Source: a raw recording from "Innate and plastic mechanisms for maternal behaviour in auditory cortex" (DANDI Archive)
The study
Mouse pups away from the nest emit ultrasonic distress calls, and virgin females can learn to retrieve them while co-housed with a mother and litter. The authors imaged calcium in excitatory or inhibitory neurons of female auditory cortex during tones, pup calls and tempo-morphed calls, to ask how much call sensitivity is innate and how experience and oxytocin shape it.

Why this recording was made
It is a baseline session in a pup-naive virgin, before co-housing. Prototypical calls (most common interval between syllables) and non-prototypical calls were played; the session name lists j1a and j3a (non-prototypes) and j8a (prototype). Sound times are not stored. In vivo two-photon imaging of inhibitory neurons; a cell brightens as calcium rises with firing. The indicator is not named. One grey panel, 0 to 58.62 s, 230 frames, about 0.26 s apart, from raw frames 819-1052 of 1220. Running mean of 5 frames (1.3 s) and 1.1 px smoothing blur fast events; fine flickering grain is photon noise. Fixed contrast, gamma 0.85, enlarged 1.5-fold; no motion or bleaching correction. Scale not recorded; the picture may be rotated or mirrored.

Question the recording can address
Which labelled cells, if any, change brightness during the clip, when, and together or separately?

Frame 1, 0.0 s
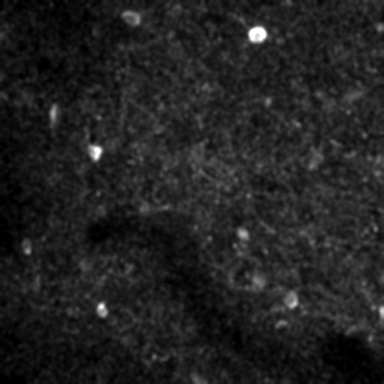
Inhibitory neurons of the auditory cortex, in a virgin female not yet exposed to pups, are being watched through their calcium. When such a cell fires, voltage-gated channels admit calcium, the indicator brightens, and the signal decays over roughly a second or more as calcium is pumped out. These interneurons release GABA onto pyramidal cells and each other, so they help set which sounds, and which call tempos, the local circuit passes on. The session tests how they respond to prototypical and non-prototypical pup calls before any maternal experience, though sound times are unknown here.

About a dozen labelled cell bodies lie scattered through the tissue, as expected for a minority population, amid a faint mesh that is probably their dendrites and axons. The cell at upper left has a bright rim around a darker centre, fitting an indicator kept mostly out of the nucleus. A dark band curving through the lower half is probably the shadow of a blood vessel, which would dim cells beneath it.

Two cells, one near the top and one left of centre, far outshine the rest. They may be firing, but strong expression or high resting calcium would look the same; only change over time can tell.

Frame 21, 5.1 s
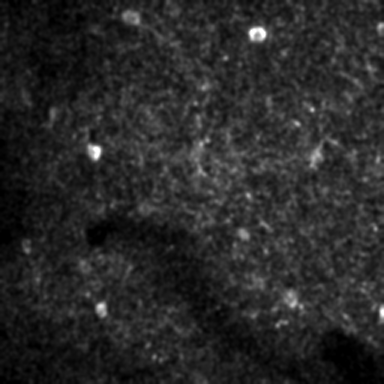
Towards the end of this interval, part of the inhibitory network probably becomes active together. From about 4.6 to 5.1 s the mesh of fine processes brightens by about a quarter across much of the field, while a previously faint cell right of centre lights up along with a forked process, probably its dendrites. The cell left of centre, the lower-left cell and both right-edge cells brighten over the same half second. Calcium entering dendrites and axons as well as cell bodies would produce this. A call, a spontaneous cortical event or a change in arousal could drive it, and without sound times these can't be separated.

Before that, the bright cell left of centre peaks near 0.5 s and fades until about 3 s, and the lower-left cell fades until about 3.6 s, consistent with calcium clearing after earlier firing. The top cell, saturated at first, loses at least 30% by 3.8 s and partly recovers, so its brightness is not all baseline.

Recruitment is uneven: the elongated cell at far left and the small cell below centre do not join. Slight shifts in cell position and outline mean a focus change could contribute.

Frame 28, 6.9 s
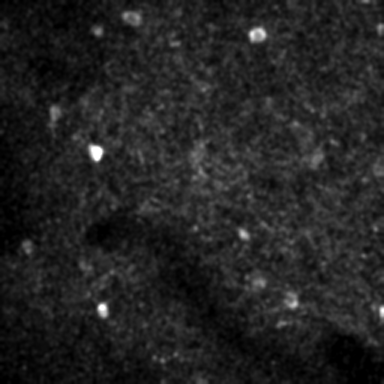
The inhibitory network probably reaches the peak of a brief shared event and then falls quiet. The mesh of dendrites and axons is brightest at 5.9 s, roughly half above its resting level, and is nearly back to rest by 6.9 s. Several cell bodies take part: the cell left of centre saturates and peaks at 6.1-6.4 s, the lower-left cell at about 6 s, and the two right-edge cells and the small cell beside the upper-left neuron within the same second. In striatal cholinergic interneurons such a signal sums the spiking of many cells (PMC6338468), and a similar origin is likely here.

Not every cell joins. The upper-left neuron keeps its ring and rises no more than its surroundings, while the top cell loses almost a third of its brightness, perhaps because other interneurons inhibit it.

Depth changes can make small structures brighter or dimmer (PMC7318612), and the far-left cell emerging after the peak may reflect one. A shift alone is a poor explanation for brightening spread evenly over the field with one neuron's ring unchanged. A call, spontaneous activity or arousal could drive the event.

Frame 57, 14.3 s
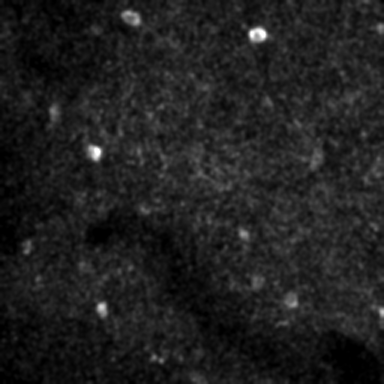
The cell left of centre and the lower-left cell clear their calcium after the shared event, then join a second, weaker one. The first fades from 6.9 s to a low by about 9.5-10 s. The lower-left cell rebounds at 8.4-9.2 s before dropping to its low by 10.8 s. A decline over seconds fits firing that tapers off while calcium is pumped out, and the staggered falls suggest each cell has its own drive. The upper-left cell keeps its ring throughout, so neither bleaching nor a general loss of signal explains the fading.

From about 11 s the mesh rises again, to only 15-20% above rest at 12.8 s. The cell left of centre and the lower-left cell peak together at 13.1 s, with both right-edge cells at 12.5-13 s, and all dim by 14.3 s. The top cell is near a low as this begins and recovers only at 13.6 s. Shared input could recruit these cells. The elongated far-left cell, the cell right of centre and a structure above the vessel shadow brighten too, so a change of depth may inflate the rise. Without sound times, no cell can be called call-responsive.

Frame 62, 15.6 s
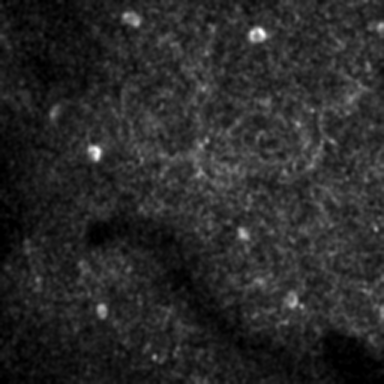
A new network-wide rise in calcium probably begins at the end of this interval. The mesh of fine processes sinks to its lowest by 14.8 s, then from about 15.1 s brightens steadily across the field, strongest in the centre and upper right, and by 15.6 s is almost 50% above that low. A thin forked process, probably the dendrite seen near 5 s, brightens with it. So do the lower-left cell, the small cell below centre and both right-edge cells, which had all been low or dim at about 15 s.

The cell left of centre also dims until 15.1 s and rises by 15.6 s, with the same onset as the mesh to within the 1.3 s averaging. Shared input would explain so many cells and processes turning together. The top cell goes the other way, losing about a tenth of its signal between 14.3 and 15.6 s, so this is not a uniform gain in signal.

The cell body right of centre fades before its process appears, so a small depth change may be mixed in. A call or arousal could also supply the drive.

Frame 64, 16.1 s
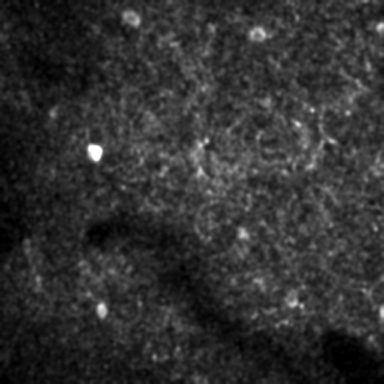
The inhibitory neuron left of centre is now probably firing strongly as part of a network-wide rise. Its cell body brightens by half from 15.6 to 16.1 s until the darker notch inside it is lost and much of it reaches the display limit, so the true size of the calcium rise can't be judged. The 1.3 s averaging hides how abruptly it began.

The mesh brightens by a further quarter over the same half second, and the forked dendrite stands out with it. The lower-left cell gains about 40%, the two right-edge cells about a third or more. Dendrites, axons and several cell bodies rising together fit a shared input, whether a call, arousal or a spontaneous event.

The top cell loses brightness meanwhile and its nucleus reappears, as it did when the mesh peaked near 6 s. It may be inhibited by the interneurons now firing, though a depth change could also dim one cell. The upper-left neuron keeps its ring unchanged, which limits how far the plane can have moved.

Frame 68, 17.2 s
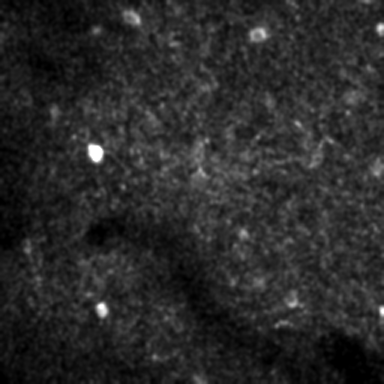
The shared event in the inhibitory network passes its peak and the fine processes clear first. The mesh is brightest at 16.4 s, about two-thirds above rest, and has given up about half of that rise by 17.2 s, along with the forked dendrite. It peaks 10.5 s after the previous strong event. Thin dendrites and axons have a high surface-to-volume ratio, so their calcium signal falls faster than that of cell bodies, as reported in other interneurons (PMC6338468).

The inhibitory neuron left of centre peaks slightly later, at 16.6-16.9 s, and is still largely saturated at 17.2 s. The lower-left cell and both right-edge cells peak at 16.4-16.9 s and ease off, while the small cell beside the upper-left neuron brightens with them and the small cell below centre is already fading. One common drive with different durations of firing or clearance would explain this order.

The top cell stays dim throughout. Diffuse patches on the right, perhaps out-of-focus cell bodies, suggest some depth change as well, but it is not needed to explain the mesh.

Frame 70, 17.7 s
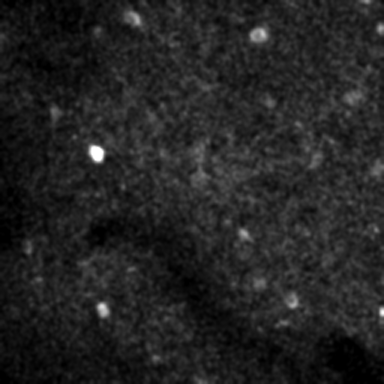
The network event is nearly over, and the inhibitory neuron left of centre is beginning to clear calcium. The mesh and forked dendrite are close to their resting level by 17.7 s. The neuron left of centre is still bright, but its saturated area shrinks by about a third over this half second, so its firing has probably slowed. It outlasts the mesh by roughly half a second to a second.

The other participants fall at different rates: the upper right-edge cell loses about a third of its signal, the lower-left cell about a quarter, and the lower right-edge cell only slightly. The small cell beside the upper-left neuron also fades. A shared onset followed by unequal decline fits cells that differ in how long they fire or how fast they remove calcium.

The top cell remains dim. The cell near the lower right changes from a partial crescent towards a ring with a dark middle, so the plane may be moving slightly as well.

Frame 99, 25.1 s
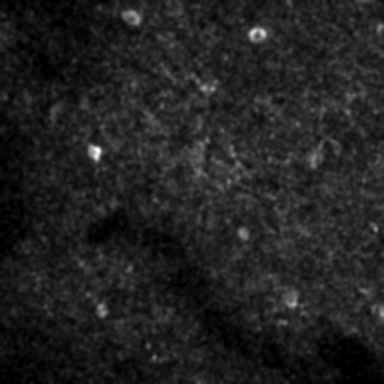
The inhibitory neuron left of centre has probably stopped its strong firing and is clearing calcium. It falls out of saturation by about 18.9 s, its notch returns, and it then wavers around a lower level to 25.1 s, with small peaks near 19.7 and 22.0 s that suggest weaker firing. The lower-left cell fades to a low by about 20.5 s and rises briefly with its neighbour at 22.0 s. The small cell below centre does the opposite of its neighbours, brightening to a peak near 19 s as they fall, so it seems to follow a separate drive.

The mesh stays near its resting level throughout, so no network-wide event occurs here. The tissue does move: the field slips sideways most at about 20 s, and from 23.3 s thin processes including the forked dendrite stand out sharply although the mesh as a whole is no brighter. That is what a depth change looks like in this field, and it differs from the broad brightening near 6 and 16 s. Without sound times, the earlier burst cannot be assigned to a call.

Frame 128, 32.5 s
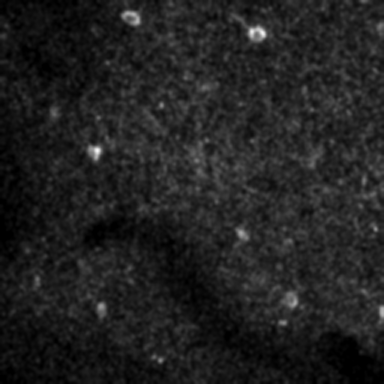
The inhibitory network probably has only a weak shared event in this interval. The mesh rises from about 25.9 s, peaks near 26.9 s at some 15-20% above rest and is back down by 28.4 s, 10.5 s after the strong event at 16.4 s. The lower right-edge and lower-right cells brighten modestly with it, but the cell left of centre, the lower-left cell and the upper right-edge cell do not. If the same input recurs, it recruits far fewer cells this time.

Single cells then follow their own courses. The top cell brightens by about 40% to a peak at 27.9 s, after the mesh has faded. The small cell below centre is faintest at the same moment, then peaks at 29.2 and again at 31.7 s, which resembles repeated firing. The neuron left of centre falls to a low near 28.9 s, recovers at 30.5 s and is dim again by 32.5 s.

The forked dendrite fades by 28.7 s and a diffuse patch replaces it, so some of these changes may be focus. No call response can be identified.

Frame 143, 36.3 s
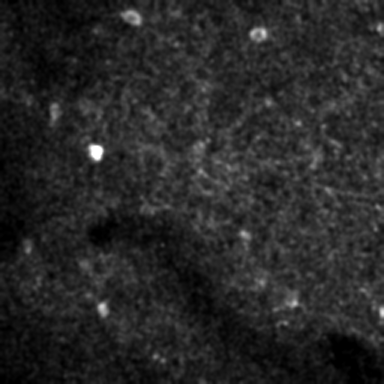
The inhibitory neuron left of centre is probably entering another strong bout of firing. Its cell body brightens in steps from about 33 s, then climbs steeply from 35.8 s, loses its notch and largely reaches the display limit by 36.3 s. The first, slow part precedes any change in the surrounding mesh. The steep part coincides with a new rise in the mesh, which stays at rest until about 35.8 s and is a sixth brighter by 36.3 s, so the cell's own activity is now joined by a wider event. The upper right-edge cell rises with it.

Other cells follow different time courses. The top cell dims to a low near 34.3 s. The lower-left cell stays low until 33.8 s, climbs from 34.3 s to a plateau by 35.3 s, and the small cell below centre peaks at 34.8 s and has faded by 35.8 s. Separate drives could explain this.

Some movement is mixed in: the field slips slightly between 33.5 and 35.5 s and the elongated far-left cell emerges, so the earlier steps are less certain than the final rise. No call response can be assigned.

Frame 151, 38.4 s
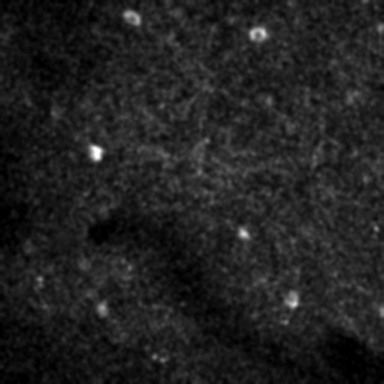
The inhibitory network passes the peak of another shared event and clears calcium. The mesh is brightest at 36.9 s, about a third above rest, and is back to rest by 38.1-38.4 s. This is 10.0 s after the weak event near 26.9 s and about 20.5 s after the strong one at 16.4 s, so the events recur at nearly equal intervals of about ten seconds. A timed input, such as playback of calls, would produce that spacing.

The neuron left of centre peaks at 37.1 s, stays largely saturated to about 37.6-37.9 s, and its notch returns by 38.4 s. The upper right-edge cell brightens and falls with the mesh, while the lower-left and lower right-edge cells dim from about 37.5 s. The lower-right cell peaks later, at 37.6 s, and the small cell below centre is flat until about 37.9 s before brightening as the others fall. Different cells thus take different shares of the event.

The elongated far-left cell fades by half, probably because the plane drifts, but the upper-left neuron's ring is unchanged. Without sound times the link to calls remains a guess.

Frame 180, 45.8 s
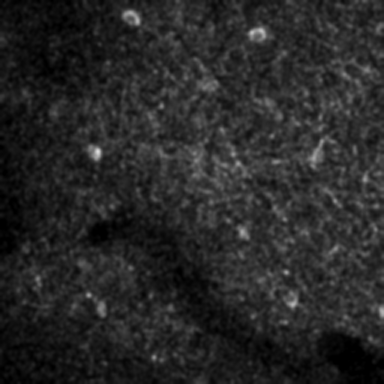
The inhibitory neuron left of centre probably has another, smaller bout of firing and then clears its calcium. It lingers at moderate brightness after 38.4 s, rises from about 42 s to a peak at 43.3-43.5 s, drops by 44.5 s and is dim by 45.8 s. A slight rise in the mesh and in both right-edge cells peaks at about 42.5-43 s, so this bout may be part of a weak shared event.

The top cell swings more than before: it brightens by about half to 39.9 s, falls back by 42.0 s, recovers at 43.3 s and dims again by 45 s, while the upper-left cell changes little. Firing in the top cell explains this better than a fixed high baseline, though focus may add to it.

From about 42 s the cell right of centre re-emerges, and by 45.8 s its body tapers into the forked process, supporting the idea that this is its dendrite. The mesh brightens slowly from 44 s and more sharply at 45.8 s. The gradual part, with new processes in view and the lower-right cell losing its outline, may include a depth change; calcium may also be rising. No call response can be assigned.

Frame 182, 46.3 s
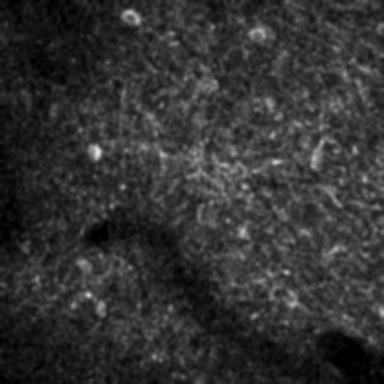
A strong rise in calcium is probably sweeping through the inhibitory network's dendrites and axons. In half a second the mesh brightens by about a third over the whole field, strongest in the centre and right, roughly ten seconds after the event near 36.9 s. The cell right of centre and its forked dendrite stand out with it. Near the lower-left cell, a diffuse body and a beaded arc, possibly a neurite, light up.

The cell bodies lag behind. The neuron left of centre brightens by only about a fifth and its notch partly fills, while the lower-left cell rises only a little. Input arriving first on dendrites, or firing in cells outside the plane whose processes run through it, could give this order.

The top cell dims while the mesh rises, as near 6 and 16 s, and a faint patch appears beside it. Its ring and that of the lower-right cell also lose definition, so a small depth change may accompany the event. No call response can be assigned.

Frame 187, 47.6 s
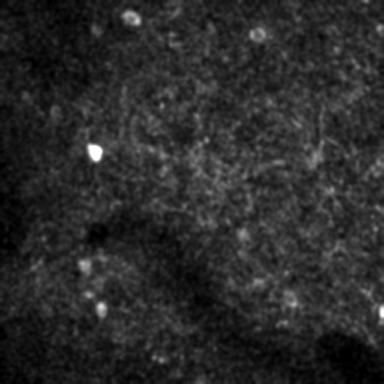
The inhibitory network reaches a strong peak and its cell bodies catch up. The mesh is brightest at 46.8 s, about three-quarters or more above rest and the largest rise so far, then falls quickly to 47.6 s. It comes about ten seconds after the last event, continuing the regular spacing expected of a timed input.

The inhibitory neuron left of centre brightens steadily from 46.3 s, loses its notch and is largely saturated by about 47.1 s, staying so to 47.6 s. It reaches half its rise some 0.7 s after the mesh does. The lower right-edge cell climbs alongside it and peaks near 47.6 s, and the lower-left cell follows only from about 47.1 s. Staggered rises fit a shared input that reaches or drives each cell at a different strength. The upper right-edge cell, which joined the events near 6, 16 and 37 s, barely changes, so recruitment varies from one event to the next.

The top cell is near its dimmest and the small cell beside the upper-left neuron reappears. The plane may also be settling as the beaded arc fades. Calls, spontaneous activity and arousal all remain possible drivers.

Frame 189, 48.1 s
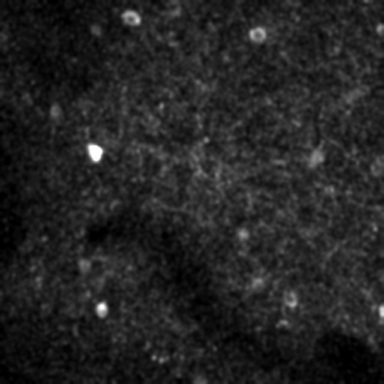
The inhibitory neuron left of centre is probably still loaded with calcium while the network event ends around it. The mesh and forked dendrite fall nearly to rest by 48.1 s, but the neuron stays largely at the display limit throughout, so ongoing firing and slow clearance cannot be told apart. The lower-left cell keeps brightening and rounds up by 48.1 s, more than a second after the mesh peaked, even as the diffuse body and small spot above it fade. It therefore rises late in this event, either because its drive arrives later or because the focal plane is better centred on it. The lower right-edge cell has already lost about a fifth of its signal, so the three cells share an onset only loosely and do not share a duration.

The cell body right of centre reappears, the far-left cell re-emerges and the lower-right cell becomes a clearer ring, which suggests that some return of depth accompanies the fading. The top cell regains a clear ring and begins to brighten as the mesh falls, again opposite to the network.

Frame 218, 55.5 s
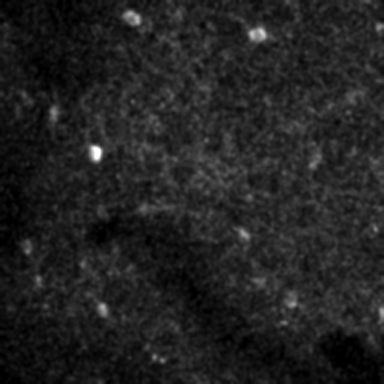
The inhibitory neuron left of centre has probably ended its burst and is clearing calcium, before activity starts to build again. It leaves saturation, its notch returns by 50.7 s, it reaches its dimmest at about 52.7 s, then partly recovers by 55.0-55.5 s. The lower-left cell falls faster, mostly by 49.4 s, and recovers only slightly, so the two may share an onset without sharing how long they fire.

Other cells peak while these are low: the top cell at 51.7 s, the small cell below centre at 52.7 s. The upper-left cell does not brighten with the top cell, which supports some real firing in the top cell rather than high baseline alone. This staggering argues against one common drive. The mesh shows only a weak rise, about 15-20% at 53.0 s, as the lower right-edge cell brightens and the top cell dims.

Focus remains a rival explanation for the late changes. From about 54 s a cell at the lower far left, the elongated far-left cell and a streak above the vessel shadow emerge together while the mesh is flat, as a slow drift in depth would give, so part of the late recovery may be refocusing. No call response can be assigned.

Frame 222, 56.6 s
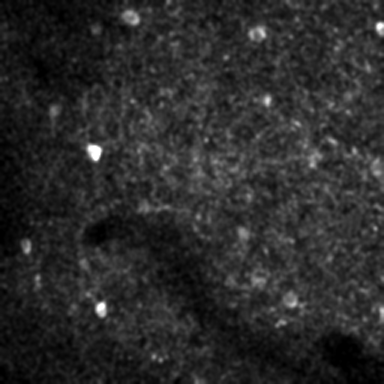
The inhibitory network is probably entering another shared event, about ten seconds after the last. The mesh rises from about 56.1 s and is more than a third brighter by 56.6 s, and a cluster of cells rises with it. The lower-left cell doubles in brightness and the upper right-edge cell more than doubles, having been silent in the event near 47 s. The cell at the lower far left and a compact spot on the right light up too. The neuron left of centre brightens later and more modestly over this interval, from about 56.1 s, and is losing its notch and partly saturated by 56.6 s.

Shared input or arousal could recruit all of these, but the mix of cells differs from event to event: here the lower-left and upper right-edge cells lead. If the inputs are calls, different calls could engage different interneurons. The top cell dims a little and the small cell below centre changes little, so the rise is not a general gain in signal.

A curved neurite and a cell at the right edge also come into view, so some depth change may inflate these rises. No call response can be assigned.

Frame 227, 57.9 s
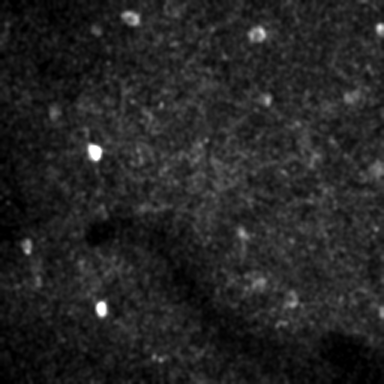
The shared event peaks and ends, leaving the inhibitory neurons left of centre and at lower left loaded with calcium. The mesh is brightest at 56.8 s, about 40% above rest, and nearly back to rest by 57.9 s. This is the fifth strong event, and with the weak one near 27 s they are spaced by 10.0-10.5 s, more regular than spontaneous firing usually is and consistent with a timed stimulus.

The neuron left of centre stays largely saturated throughout, peaking at about 57.3 s, so continued firing and slow clearance look alike. The lower-left cell keeps brightening to 57.3 s and holds close to that level as the mesh fades, its strongest signal of the clip so far. The upper right-edge cell instead loses about a third of its brightness by 57.9 s, and the compact spot fades from 57.1 s, more like the mesh. Cells sharing an onset therefore differ in how long they fire or how fast they clear calcium.

A diffuse patch, probably an out-of-focus cell body, emerges on the right, so some depth change is present too. No call response can be assigned.

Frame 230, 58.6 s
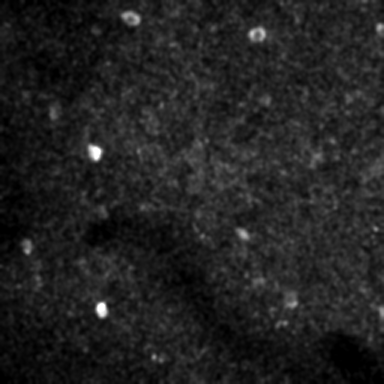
The inhibitory neuron left of centre is probably past the peak of its burst and clearing calcium. Its saturated core shrinks over the last half second and its notch starts to return by 58.6 s. The upper right-edge cell falls to moderate brightness, while the lower-left cell stays close to the display limit. The three rose close together but are declining at different rates, which fits a shared drive with different firing durations or clearance, though unequal focus could add to it.

The mesh has returned to its resting level, and the compact spot and the diffuse bodies on the right fade, while the small cell below centre consolidates into an oval and the top and upper-left cells keep clear rims around dark nuclei.

Across the clip, dendrites, axons and a changing subset of cell bodies brightened together about every ten seconds. A timed input such as the calls is a good candidate, but without sound times none of these cells can be called call-responsive.

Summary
Inhibitory neurons release GABA and so shape which sounds the auditory cortex passes on. When they fire, calcium enters and the indicator brightens, then fades as calcium is pumped out. The main event here is a brief, shared rise across the network. The mesh of dendrites and axons brightened over the whole field at 5.9, 16.4, 36.9, 46.8 and 56.8 s, by roughly a third to more than three-quarters, for about 1.7 s each time (1.3 s averaging included), and weakly (15-20%) at 26.9 s. The neuron left of centre joined all five strong events and was largely saturated at about 5.6-6.9, 16.1-17.9, 36.3-37.9, 47.1-48.6 and 56.6-58.1 s. The lower-left and right-edge cells joined in varying combinations.

The tissue also drifted somewhat in depth, as when thin processes sharpened near 23-24 s without the mesh brightening. Drift alone does not explain the strong events: the brightening was similar in proportion across the field, the fine pattern stayed largely the same, the upper-left neuron kept its ring, and sideways motion did not track the mesh. A small depth change probably adds to the event near 47 s.

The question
The movie answers this largely. Several cells change, partly together. The neuron left of centre and the mesh rise together: compare 14.8 with 16.4 s, or 55.5 with 56.8 s. The lower-left cell joins strongly near 6, 17 and 57 s but late near 48 s. The upper right-edge cell joins near 6, 16, 37 and 57 s but not near 47 s; the lower right-edge cell is prominent near 47 s but not near 57 s. The top cell tends to dim as the mesh brightens, and the small cell below centre peaks at other times (near 19, 35 and 53 s). The upper-left cell is nearly steady. The rises overlap, while the falls are staggered. Saturation and depth drift make some sizes uncertain, and without sound times no change can be assigned to a call.

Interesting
The six events follow a spacing of about 10.2 s with a scatter of about 0.2 s. A timed stimulus, such as playback of calls, could pace them, with different call tempos recruiting different cells. Confidence is moderate: weaker rises, as at 12.8 and 53.0 s, fall off this spacing, and a slow internal rhythm or repeated arousal is not excluded. Aligning the trace to the sound log, with running and pupil size recorded, would test it.

The top cell dims as the network brightens, here and in another session of the same cells. Other interneurons may inhibit it; in auditory cortex, individual somatostatin cells can be raised or lowered by arousal (PMC10216262). Confidence is low to moderate, because depth could contribute. A calcium-independent second fluorophore and subtype staining would help.

Near 47 s the mesh led the cell bodies, by about 0.7 s for the neuron left of centre and more for the lower-left cell. Processes of cells outside the plane may have been active first. Confidence is low, given the averaging and possible depth change. Faster volumetric imaging would separate these.

